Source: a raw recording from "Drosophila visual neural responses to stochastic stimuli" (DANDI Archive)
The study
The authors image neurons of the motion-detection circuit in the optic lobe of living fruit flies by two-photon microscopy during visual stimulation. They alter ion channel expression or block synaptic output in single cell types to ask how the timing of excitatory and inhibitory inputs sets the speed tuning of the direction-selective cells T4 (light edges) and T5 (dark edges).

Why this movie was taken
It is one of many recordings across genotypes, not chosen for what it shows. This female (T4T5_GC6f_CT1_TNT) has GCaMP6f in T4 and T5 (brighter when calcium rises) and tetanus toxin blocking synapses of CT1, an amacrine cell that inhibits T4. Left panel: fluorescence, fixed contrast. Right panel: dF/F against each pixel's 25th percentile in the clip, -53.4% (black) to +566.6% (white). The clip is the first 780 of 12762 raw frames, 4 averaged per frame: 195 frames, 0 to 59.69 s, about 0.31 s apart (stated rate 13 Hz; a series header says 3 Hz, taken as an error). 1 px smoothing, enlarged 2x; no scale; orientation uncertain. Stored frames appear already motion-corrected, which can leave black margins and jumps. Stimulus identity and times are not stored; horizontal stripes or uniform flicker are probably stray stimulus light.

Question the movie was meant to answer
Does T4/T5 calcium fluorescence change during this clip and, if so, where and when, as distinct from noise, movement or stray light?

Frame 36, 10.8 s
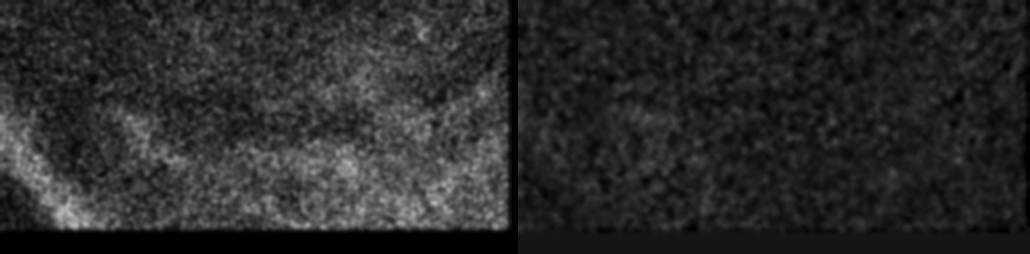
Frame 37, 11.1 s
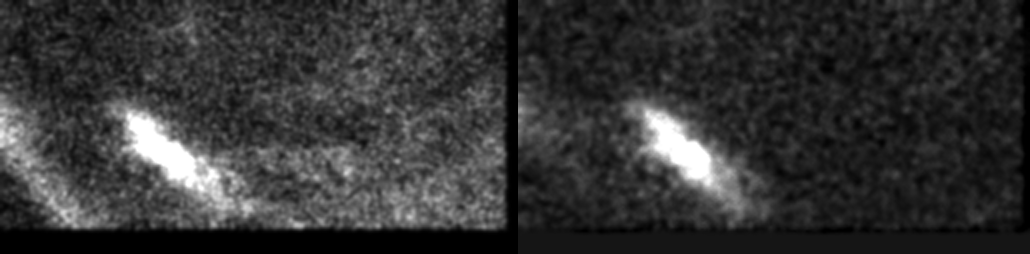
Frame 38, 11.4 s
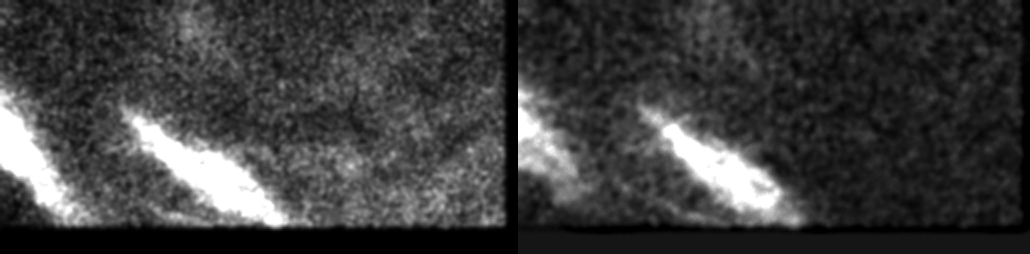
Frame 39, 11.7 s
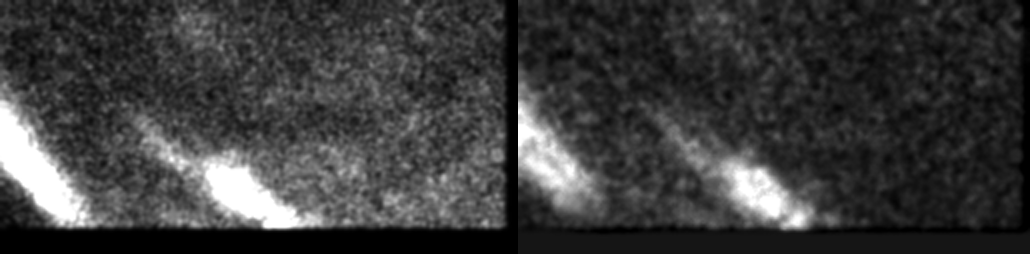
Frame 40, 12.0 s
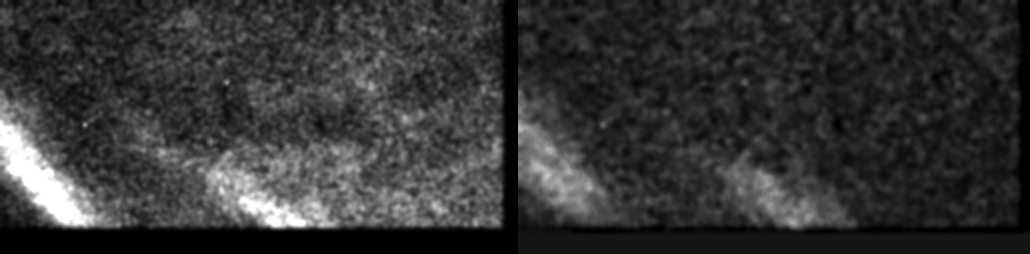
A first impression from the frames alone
One strong wave of T4/T5 calcium travels along one narrow strip and the band while the rest of the neuropil stays silent. Seen: after a weak onset at 10.8 s, the strip's near half is near the top of the dF/F scale at 11.1 s. At 11.4 s its far half and the band are bright. At 11.7 s the near half is recovering while the far half and the band's lower part are active, and by 12.3 s both are nearly over. The broad neuropil, which has equal or higher resting fluorescence, stays at baseline. Known: T4/T5 neurites are retinotopic and their terminals are sorted into direction layers. Inference: one bright edge crosses neighbouring receptive fields and drives cells of one preferred direction. Fast recovery behind the front occurs with CT1 output blocked.

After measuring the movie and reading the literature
One light-edge-like sweep along a motion-cell strip
Once in a minute a bright calcium pulse sweeps along one narrow strip of the fly's motion-sensing cells and a neighbouring band; a bright edge crossing the fly's view is the likeliest cause, but the sweep was seen once in one fly and the stimulus was not recorded.

T4 cells answer bright edges moving in their own direction and lie side by side as a map of the visual field, so a passing edge should light them up in sequence. The first reader saw this in one strip and a band. Repeats in this fly, the stimulus log and the unaveraged frames could not be tested, so the cause remains an inference.

What is seen is one event in one fly. Calcium rises more than four-fold over baseline, and the bright region slides along the strip by about 34 pixels per frame. Both sides of the pulse are ordered in time; in the band only the onset is. A stricter single-plane fit of strip and band together just fails (R2=0.38). Neuropil next to the strip's tip also brightens briefly; farther out it stays quiet. The image moved by up to 4 pixels, too little to make the sweep. Averaging four frames and clipping at the peak coarsen the timing but cannot create the order. The excerpt covers 780 of 12,762 frames, so 'once' applies to this minute only.

Stray light rises and falls alike in all six movies, which suggests one shared protocol. In 2 of 5 other movies fronts occur at four moments near the light changes, reversing direction between the first and second pair. The simplest reading is a light and a dark edge one way, then both the other way. The main event falls at the first of these, and nothing convincing occurs at the other three. That suits T4 cells of one direction, at about 45%; some moving-edge response is about 65%.

Several results count against this. A chance event would land in one of the four windows about one time in four. The two other toxin flies show no front there, and ordered fronts also pass the test away from the epochs in four movies. If the band holds T4 dendrites, all four subtypes should be present (PMC5435463) and it should answer the reversed edge, as the control's band does; it did not. The fly may simply not have responded then. Silence in the wide neuropil is no proof of layer sorting either, as nothing in the clip clearly excites it.

Fast recovery is ordinary: 0.70 s, against 0.57-0.76 s in one control and two channel-altered flies. Map order, ON preference and direction layers are established (PMC5582866); the source paper could not be opened. The deciding test is to align every epoch in this recording and ask whether the strip answers each repeat of one light edge and never its reverse.

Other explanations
1. Spontaneous or state-related burst, or a response that happened once at stimulus time (about 18%). For: 1 event, 0 of 2 sister flies, band silent in epoch 3, 4 px movement in frame 38. Against: falls in epoch 1, ordered, and 0 of 69 windows away from epochs hold such a front in this movie. But fronts away from epochs pass the same test elsewhere: 7 of 69 windows in other2, 2 in other3, 17 in other5, 4 in other6, 0 in other4 (windows overlap), so an ordered front alone does not prove a stimulus.
2. Self-propagating wave from lost CT1 inhibition (about 7%). For: toxin line, at least 461%. Against: fronts also occur in toxin-free flies; activity fades within about 60 px of the tip. Not excluded.
3. Full-field brightening with cell-to-cell delays (about 8%). Against: reversed fronts in other4 and other6; not excluded in this fly.
4. Movement, focus or stray light (under 2%). Against: 4 px against 34 px per frame; outside tissue the rise is at most about 30 raw units, in the strip over 400.
5. Neuropil silent because unstimulated or unresponsive. Open: it has no convincing response in any epoch (one square at x468, y168 reaches z=4.8 in epoch 3).

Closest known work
Nearest: PMC5582866 (Haag et al. 2017, passages opened): optic lobe retinotopic, T4 selective for brightness increments, terminals sorted into four direction layers, selectivity to ON and OFF edges about 0.8. Same: one layer-like strip active in one epoch. Differs: no CT1 block, no travelling front in the passages read.
PMC5047565 (2016, passages opened): each direction activates one sublayer. Differs: gratings, averaged maps.
PMC5435463 (T4 connectome, 2017, passages opened): four T4 subtypes per column with dendrites in M10, where CT1 also arborises; it argues against the simplest reading of the silent band.
PMC13211874 (C2/C3 block, 2026, passages opened): losing GABAergic C2/C3 raises null-direction responses; here none is detected, but in other cells and one fly.
PMC8371135 (2021, passages opened): CT1 as T5 input.
Left as new: at most one CT1-TNT fly with one front. No paper on a T4 front under CT1 block was found in 9 searches; that is not proof of absence.

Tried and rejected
- Corrected from my first version: shifts 'at most 0.6 px' (frame 40 was 0.8 by phase correlation; fixed-region matching gives 4 px in frame 38); 'background changes by a few units' (up to about 30 raw); 'neuropil at or below the median' (rises next to the tip); 'toxin-free' half-widths now named by genotype, with only one control.
- Phase correlation in frames 37-39: unusable.
- Whole-field plane fit in the main movie: R2=0.38, not a pass. Kept as a negative.
- Broad-window strip fit: r=0.03; event-frame measure r=0.97.
- Global 'top pixels' trace: inflated by the bottom margin line late in the clip.
- Front in other2 and other3 at the epochs: none.
- Half-width as a CT1 effect: none seen.
- Weak responses in epochs 3 and 4 (one square each; band top 34% in epoch 4 against a quiet maximum of 21%): within the range of clear windows (0-13 squares), so not claimed as responses or as proof of none.

